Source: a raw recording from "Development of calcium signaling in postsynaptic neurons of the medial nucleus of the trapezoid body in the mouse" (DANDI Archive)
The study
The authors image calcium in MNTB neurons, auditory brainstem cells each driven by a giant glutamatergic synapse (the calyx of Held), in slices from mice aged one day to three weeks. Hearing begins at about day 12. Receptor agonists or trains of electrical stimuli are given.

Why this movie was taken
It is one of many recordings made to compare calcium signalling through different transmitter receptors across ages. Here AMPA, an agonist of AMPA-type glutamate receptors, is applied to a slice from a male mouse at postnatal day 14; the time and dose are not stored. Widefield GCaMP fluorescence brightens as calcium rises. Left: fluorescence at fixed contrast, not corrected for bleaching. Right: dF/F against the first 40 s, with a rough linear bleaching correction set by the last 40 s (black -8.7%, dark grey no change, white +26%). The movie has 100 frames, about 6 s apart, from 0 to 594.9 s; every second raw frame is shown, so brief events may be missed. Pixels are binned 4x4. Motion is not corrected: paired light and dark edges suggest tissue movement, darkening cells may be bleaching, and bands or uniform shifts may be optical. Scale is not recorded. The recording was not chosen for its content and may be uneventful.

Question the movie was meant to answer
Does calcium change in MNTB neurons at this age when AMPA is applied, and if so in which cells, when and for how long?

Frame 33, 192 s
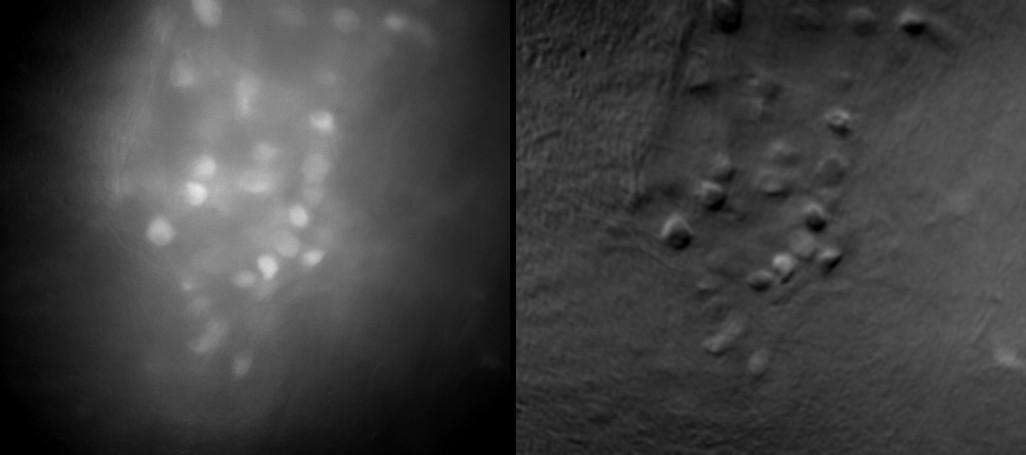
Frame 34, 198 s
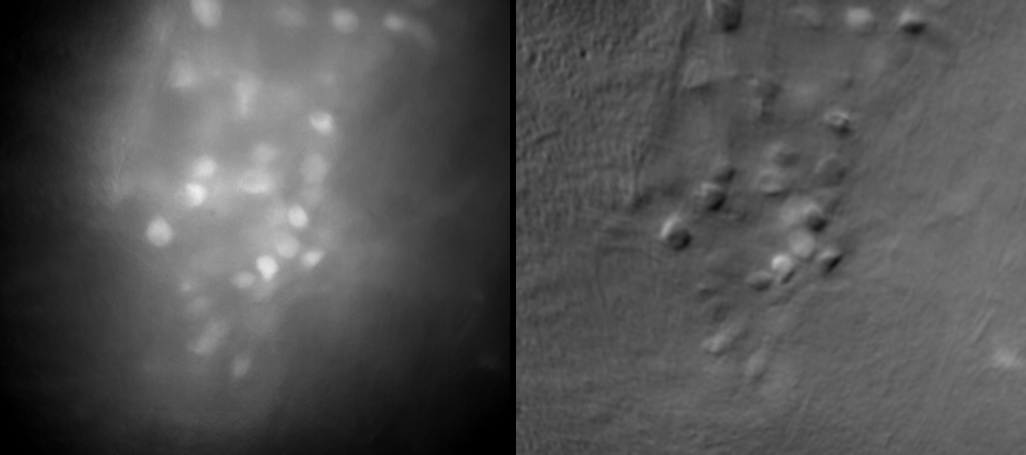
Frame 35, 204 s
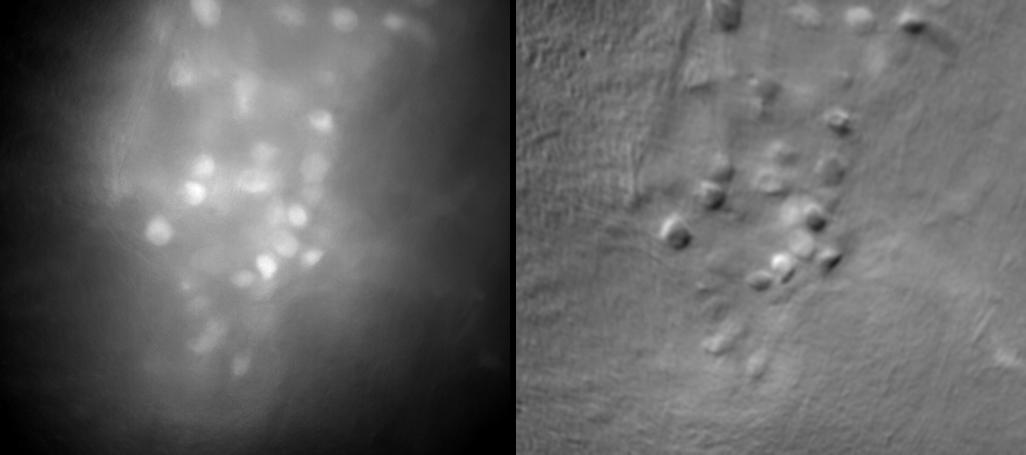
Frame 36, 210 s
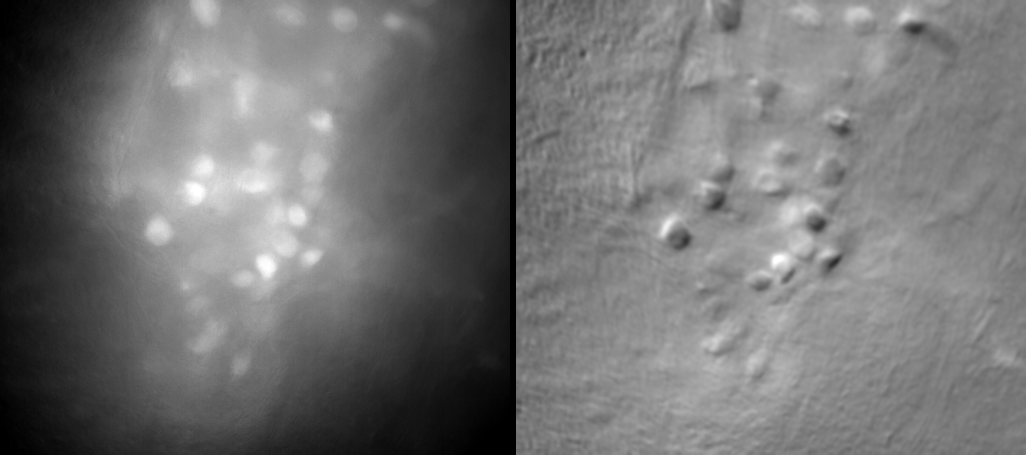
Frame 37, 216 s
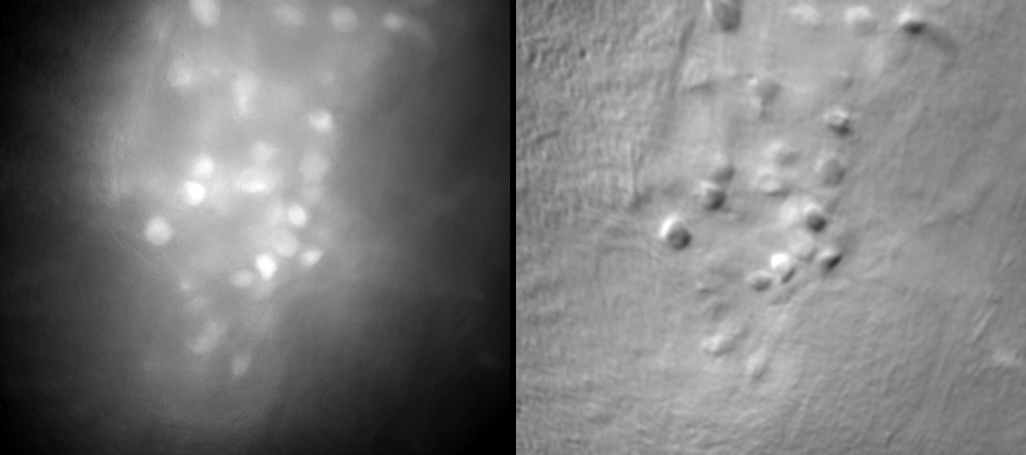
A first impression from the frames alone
Dim somata respond while the brightest, sharply focused neurons do not visibly join. Seen: the round soma, inconspicuous at 186 s, lightens across its whole body by 192 s, and two dim far-row somata follow by 198-204 s. The large edge neuron and other bright somata keep only displacement rims and look darker in dF/F than the brightening tissue. Inference: the bright cells may have high resting calcium or damage, strong potassium currents or buffering, or near-saturated GCaMP. Scattered light adds to the same baseline, so low dF/F in a bright cell does not prove that calcium stayed flat. If brightness predicts non-response, pooling cells by dF/F would bias the age comparison.

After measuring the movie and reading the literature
Three faint neurons respond; conspicuous ones barely do
In one young mouse brainstem slice, three nerve cells that were faint at rest brightened strongly when an AMPA-receptor drug arrived, while 17 of 18 conspicuous cells gained less than 10% beyond the glow around them; the pattern was partly seen in one of two other same-age drug recordings, and its cause is untested.

The cause cannot be tested here: there is no death dye, depth information or maximal-calcium endpoint. What can be measured is which somata brighten beyond the field-wide glow that follows AMPA. I inverted the display to linear units (checked), registered and tracked the cells, and subtracted local surround.

The first reader's contrast is real in this slice. The round faint soma steps up at 192 s and the two far-row somata follow; these three gain 57-86% of their own resting contrast. Among 18 conspicuous somata, 17 gain less than 10%; the eight brightest have a median of 1%. Five of those eight never reach the display ceiling, focus is stable across the response, and an injected 20% rise is recovered in all eight. Binning and frame skipping could not create this.

Several results narrow it. Six conspicuous cells show small gains of 4-9%, just above their pre-drug range, and wider regions raise three cells to 12-22%, so 'weak' is safer than 'silent'. Cell E rises early and clips. The injected control works poorly in some mid and faint cells. Mid-bright cells are as weak as the brightest (p=0.90), a dim cell also failed, and brightness does not rank response across 21 cells (rho=-0.26, p=0.25). The faint cells were chosen because they brightened.

Repetition is mixed. In a second P14 animal seven of seven soft round somata gain 53-106%, while three sharp ones reach 20, 2.5 and 0.5%, two of them 16-18% early. In a third, bright cells do respond (8 of 9), mostly modestly, with no brightness relation. Electrical stimulation in the same animal shows no relation. The P21 movies cannot decide.

Injured, GCaMP-filled cells are my best guess at about 50%: they are known not to join evoked activity in acute cortical slices (PMC11232372). Near-saturated indicator and real differences between cells remain open.

The practical point is modest. The source paper averages raw intensity over in-focus cells, with no background subtraction mentioned in the passages I read, and reports similar percent changes across cells. Here the bright cells' raw rise of 14.3 +/- 1.5% is no more than their surrounds' 16.8%. Whether such slices affected the published averages is unknown. Silent filled cells and widefield contamination are known; this is one new instance in MNTB.

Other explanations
1. Near-saturated indicator, or a high floor of brightness that shrinks relative gain, in living cells (about 20%). For: most bright cells' own light (1,100-1,450) exceeds faint cells' resting-plus-response light (about 560-930); bright cells in rec_16244284 respond but mostly modestly. Against: a responder in rec_16244110 reaches about 1,860, above its weak sharp cells (1,186-1,428), though defocus weakens that comparison. Test needed: ionomycin or high potassium; cannot be run.
2. Healthy cells differing in AMPA receptors, potassium channels or buffering (about 10%). No direct evidence; not excluded.
3. Measurement artefact (about 15%): clipping, motion, oversubtraction, bleaching, defocus. Against: five bright cells never clip; four ROI/annulus choices agree for most cells; focus is stable; injected gains are recovered in bright cells. Cannot exclude gains below about 10%.
4. Selection and small number (about 5%): three named responders in one slice. Faint cells Y, Z, AA and BB were found from the response map and are excluded from statistics.

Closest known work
PMC11232372 (opened, passages): nearest. Acute neonatal cortical slices; GCaMP-filled, calcium-loaded neurons lie mostly near the surface, correlate with propidium iodide and do not join stimulus- or seizure-evoked activity. Same: conspicuous cells do not join. Different: cortex, P8-12, two-photon, neuropil-subtracted, death dye. Left as new here: only the MNTB/AMPA instance, and the measurement that the surround matches the bright cells' raw rise.
PMC9699699 (opened, passages): nucleus-filled GCaMP neurons respond less; viral expression in vivo.
PMC5823956 (not opened; abstract): out-of-focus neuropil contaminates ROIs; a toolbox for in vivo data.
PMC13679670 (opened): source; uniform percent change.

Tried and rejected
A graded brightness-response law was rejected (and rec_16244284). The dark dot at pairC in the difference image is display clipping. The automatic blob analysis found only 3 blobs and a meaningless threshold in rec_16244110 and was replaced by manual ROIs. Annulus subtraction gave sharp1 in rec_16244110 +442, which the template fit reduced to 18% of own contrast. The template fit is invalid for W, hardly visible at rest. 'Completely silent' was dropped for 'under about 10%' after a check. Could processing create it? 4x4 binning and keeping every second raw frame cannot make one soma rise 57-86% for over 100 s and its neighbours not; 8-bit clipping can flatten B, C, E and P only; the right-hand dF/F panel does exaggerate rims and suppress bright cells, so it was not used for measurement. Late bright rims around responders (swelling or refocusing) were not pursued.

